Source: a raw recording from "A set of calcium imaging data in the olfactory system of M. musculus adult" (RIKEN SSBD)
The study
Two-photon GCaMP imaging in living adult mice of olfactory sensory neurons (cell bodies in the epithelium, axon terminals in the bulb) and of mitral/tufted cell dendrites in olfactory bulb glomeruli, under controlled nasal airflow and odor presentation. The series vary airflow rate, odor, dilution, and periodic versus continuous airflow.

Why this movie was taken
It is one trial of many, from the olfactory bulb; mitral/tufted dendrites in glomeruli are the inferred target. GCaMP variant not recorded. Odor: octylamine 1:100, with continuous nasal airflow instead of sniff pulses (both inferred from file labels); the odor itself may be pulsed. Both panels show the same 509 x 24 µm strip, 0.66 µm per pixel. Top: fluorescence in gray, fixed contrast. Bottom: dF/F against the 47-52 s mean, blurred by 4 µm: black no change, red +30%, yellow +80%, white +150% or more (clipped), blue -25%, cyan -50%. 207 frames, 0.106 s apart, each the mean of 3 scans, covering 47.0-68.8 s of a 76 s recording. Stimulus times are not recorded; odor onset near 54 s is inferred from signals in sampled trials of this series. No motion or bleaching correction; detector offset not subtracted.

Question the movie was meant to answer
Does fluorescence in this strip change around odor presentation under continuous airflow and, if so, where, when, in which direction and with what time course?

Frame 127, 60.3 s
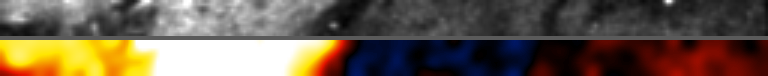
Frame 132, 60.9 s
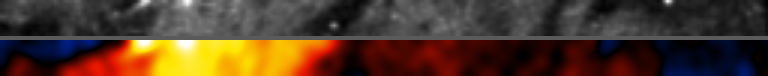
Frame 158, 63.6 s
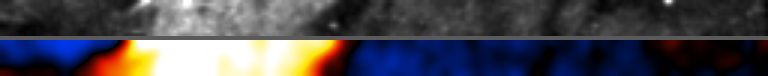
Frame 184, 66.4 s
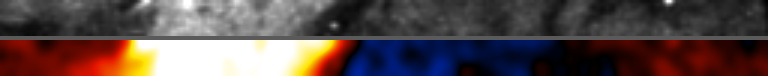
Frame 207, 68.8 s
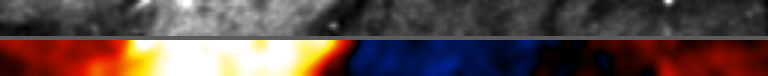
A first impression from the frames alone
After the surges stop, a glomerulus climbs slowly into a smooth plateau lasting at least 6 s. Seen: after the tenth surge the dim domain falls to about 80%, turns near 61.0 s, takes about 1 s to reach about 150%, and holds 150-170% without the 0.6 s modulation, sagging only about a tenth by 68.8 s. The plateau is close to or above the mid-level of the surge cycle, so losing the rhythmic drive did not lower average calcium. Known: signal in this domain falls by about half in 0.3 s between surges, so slow indicator decay cannot hold the plateau, and tuft coupling can support prolonged glomerular depolarization. Inference: self-sustained or rebound excitation, release from inhibition once the surges end, or steady residual octylamine on sensitive receptors. The dip followed by a slow climb is unlike simple decay.

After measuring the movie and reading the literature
Glomerulus stays active after rhythmic odor surges stop
In one trial in one mouse, one of five measured smell-processing regions dipped after ten odor-linked surges ended, recovered within about a second and stayed steadily active for nearly seven seconds, for a cause the movie cannot show but most likely odor still arriving in smoother air.

First, what is missing: no repeat trial, flow or odor trace, sensory-terminal recording or source figure was available. The cause is therefore untested, and everything below rests on one event in one of five measured domains.

What is seen is solid. The domain, probably mitral/tufted dendrites of one glomerulus, shows ten surges 0.6 s apart. After the tenth it falls to 40% of its peak, turns at about 60.9 s, climbs with a time constant near 0.6 s and holds for almost 7 s. All 56 of 56 blocks in the domain show the dip and the plateau, and all 65 plateau frames exceed the surge-cycle mean; 49 of 65 lie below the lowest surge peak. The rhythm drops about fiftyfold. The other four domains end below their surge-cycle means, and the edge domain falls far below baseline before drifting up.

The reader's relative description stands, but 150-170% cannot be read from a panel clipped at 150%. Pixels that never clip agree with the gray panel.

Could processing have made it? The strip is a thin excerpt, three scans are averaged, and gray contrast is fixed. Averaging hides rhythms above 4.7 Hz but cannot invent a one-second climb. The plateau-to-cycle ratio stays 1.14-1.17 across assumed gammas. Drift, repeated frames and gray saturation are negligible. The excerpt ends at 68.8 of 76 s, so the plateau's end is unseen, and out-of-focus light cannot be excluded.

Indicator decay fails, because fluorescence rises and then holds. I favour smooth delivery replacing pulsed delivery while octylamine continues, at about 0.5. The trough falls close to the extrapolated next trough (60.71 s), and the label 'Con' and the record's periodic-versus-continuous design fit. Against it, only one of five domains holds, the early climb is several times slower than a surge upstroke, and no odor-free rhythm precedes the odor. Lingering odor, and self-sustained or rebound excitation, stay open.

The nearest paper opened, PMC3398873, found that continuous flow evokes only a tonic component in rat bulb; PMC6597857 reports mitral excitation outlasting sensory input for seconds. What is left as new is only the dip, climb and steady level in one mouse glomerulus within one trial. The likely source, Iwata et al. 2017, may already plot it. This is a real change of a known kind; a flow trace or sensory-terminal imaging would decide its cause.

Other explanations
1. Lingering octylamine after the valve closed, driving a sensitive glomerulus. For: 1:100 odor, and only the strongest responder (1 of 5) holds. Against: the level rises until about 66-67 s, odd for clearing odor. About 0.23.
2. Self-sustained or rebound excitation, or release from inhibition. For: 1 of 5 domains holds while the edge is suppressed; slow climb; mitral excitation can outlast sensory input. Against: the domain loses about half its signal in 0.3 s between surges; nothing separates it from input. About 0.2.
3. Indicator decay: excluded by the climb itself and by a check.
4. Motion, focus, bleaching, gain, clipping: opposed by checks. About 0.03. Top-level landmark brightness did rise slightly from base to plateau (punctum contrast 0.183 to 0.233, spot flank 0.119 to 0.145), far too little for this change.
5. Light spread from a neighbour: opposed, as the adjacent edge domain is below baseline and 56 of 56 blocks respond; out-of-focus light from above or below was not testable. About 0.04.

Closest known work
NEAREST, PMC3398873 (opened, keyword passages): anesthetized rat bulb, voltage-sensitive dye, imposed sniffing at 1-10 Hz or continuous flow; continuous flow only evoked a tonic component. Same: smooth flow, tonic response. Differs: rat, population dye signal, separate trials. Left as new: a dip and climb to a steady level just above the rhythmic mean in one mouse glomerulus within one trial.
PMC3027679 (opened, keyword passages): rat; continuous deodorized flow gives no slow rhythm; cites Sobel and Tank 1993 for continuous mitral firing. Differs: electrophysiology.
PMC6597857 (opened, keyword passages): mouse two-photon; mitral responses outlast sensory input, often longer than 4 s. Differs: single inhalations, no dip and climb reported in passages read.
PMC3610170 (opened, keyword passages): apparent odor-offset responses can follow sniff bursts, so sniff data are needed.
PMC4585128 (opened, keyword passages): 30 s odor weakens later responses; different question.
PMC6397952 (opened, keyword passages): some mitral/tufted cells represent concentration changes, in either direction.
PMC6772924 (not opened; unavailable): long-lasting mitral depolarizations, cited in a check.

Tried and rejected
- dF/F panel amplitudes: rejected, clipped; gray panel and never-clipping pixels used.
- Dependence on assumed gamma: plateau/cycle 1.14, 1.15, 1.17 for gamma 1.0, 1.25, 1.6; not the cause.
- Indicator decay, motion, repeated frames: rejected.
- Persisting rhythm in the plateau: rejected, amplitude 2.4 against 127. Relative power in 0.3-4.8 Hz is below pre-odor. Anything above 4.7 Hz is invisible after three-scan averaging.
- Shared drive across domains: not supported (1 of 5 holds; detrended r -0.24 to 0.26). My first draft leaned on this and now does not.
- Map correlation as proof of identity: weakened by resting map r=0.79.
- Inter-surge decay constants were unstable, since windows include the next upstroke.
- Cannot be run: repeat trials, valve/flow/odor trace, sensory terminals, receptor or gap-junction block, source figures.

